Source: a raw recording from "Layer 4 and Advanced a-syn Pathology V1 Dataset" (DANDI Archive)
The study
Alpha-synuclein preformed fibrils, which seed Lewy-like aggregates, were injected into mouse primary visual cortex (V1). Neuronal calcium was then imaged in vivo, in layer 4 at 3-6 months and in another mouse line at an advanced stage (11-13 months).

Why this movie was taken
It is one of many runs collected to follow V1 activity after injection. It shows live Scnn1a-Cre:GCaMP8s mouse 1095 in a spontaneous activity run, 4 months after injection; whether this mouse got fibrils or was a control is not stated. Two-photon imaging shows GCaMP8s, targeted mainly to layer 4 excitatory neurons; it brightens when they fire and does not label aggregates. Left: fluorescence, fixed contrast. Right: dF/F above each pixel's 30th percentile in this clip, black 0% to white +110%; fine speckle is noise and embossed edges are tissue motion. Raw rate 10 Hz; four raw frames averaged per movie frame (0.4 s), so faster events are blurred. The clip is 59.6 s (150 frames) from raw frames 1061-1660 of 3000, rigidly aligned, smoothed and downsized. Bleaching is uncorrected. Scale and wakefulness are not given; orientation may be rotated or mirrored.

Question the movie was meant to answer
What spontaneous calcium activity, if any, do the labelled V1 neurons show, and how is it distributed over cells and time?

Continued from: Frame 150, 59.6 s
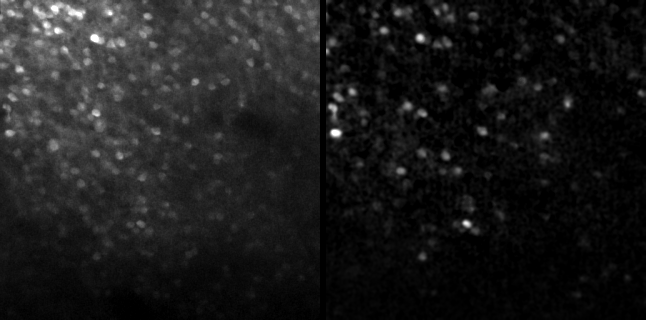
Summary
Layer 4 excitatory neurons receive thalamic input, excite one another and pass activity on, chiefly to layer 2/3. Spikes admit calcium, GCaMP8s brightens, and the signal fades as calcium is cleared. Here, firing moved among scattered neurons and small neighbouring groups. It was sparse at 0.0 s, busier from 2.0 s, busiest around 20-23 s and thinner again around 30 s. Most bouts faded within a few seconds. Others outlasted sensor decay, so repeated spiking is likely: one neuron stayed bright from 16.4 to about 27 s, and another bordering the dimmer region from 37.6 to about 51.6 s, with brief dips. A cell in the brightest cluster saturated at 41.2 s, small groups rose at 45-48 s, several separated neurons switched on together at 52.0 s, and fresh responders appeared through 59.6 s. The dark frames at 0.0, 15.2, 30.4 and 53.6-54.4 s, and much of the haze at 13.2 and 52.0 s, are mainly field-wide brightness changes that also affect barely labelled tissue. At 15.2 and 53.6-54.4 s activity did not pause; at 30.4 s it also partly waned. Tissue movement changed the imaging plane around 12-14 and 27.6-31 s.

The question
The movie answers this partly. Labelled neurons clearly show spontaneous calcium activity, distributed as staggered bouts of single cells and small groups. Of about 130 somata that were clearly active at some time, 5 to 24 were strongly raised at once, and no step switched on more than about seven, so there was no population burst. The best evidence is strong somatic signal beside quiet neighbours (0.0, 25.2, 39.6, 48.4 and 59.6 s) and rises against steady or falling surroundings (37.6, 52.8 and 54.0 s). Most detected activity lies in the well-labelled tissue, but cells in the dimmer region also respond (3-4, 25.2, 50.0-51.2 s), so fewer events there may reflect poorer detection. Changes of plane and brightness prevent a reliable count of active cells, and averaging hides fast timing. The clip cannot link the activity to fibrils, because treatment is unstated and aggregates are unlabelled.

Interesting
First, a few neurons stay bright for 8-14 s, whereas the typical cell's longest bout lasts about 2-3 s. This could mean sustained drive, intrinsic excitability or slow calcium clearance. I am fairly confident of the long signals but not of their cause, and some end as the tissue moves (27.6, 51.6 s). Full-rate traces, cell-attached recordings and known controls would separate these.

Second, five separated neurons jump within one 0.4 s step at 52.0 s and more follow in the next, the most coincident onset in the clip, just as the tissue moves. At least two were already in focus, and the pattern of surrounding cells changes little, so movement-linked arousal or shared thalamic drive is possible. Confidence is moderate to low from one event. Pupil and running records over many such events would test it.

Third, neighbours sometimes rise together (41.2, 45.2-48.4 s), perhaps through shared thalamic input or local excitation. Confidence is low, since close cells share out-of-focus light. Neuropil-corrected correlations against distance, compared with shuffled data, would test this.

Fourth, several somata active at 0.0 s appear active again at 39.6 s, while a largely different set dominates at 25.2 s. This is probably not a recurring ensemble: outside strongly active cells, the pattern of visible somata at 17-27 s also differs from the earlier and later stretches, which resemble each other more. A departing and returning focal plane explains much of the exchange. Volumetric imaging with an activity-independent label would distinguish the two.

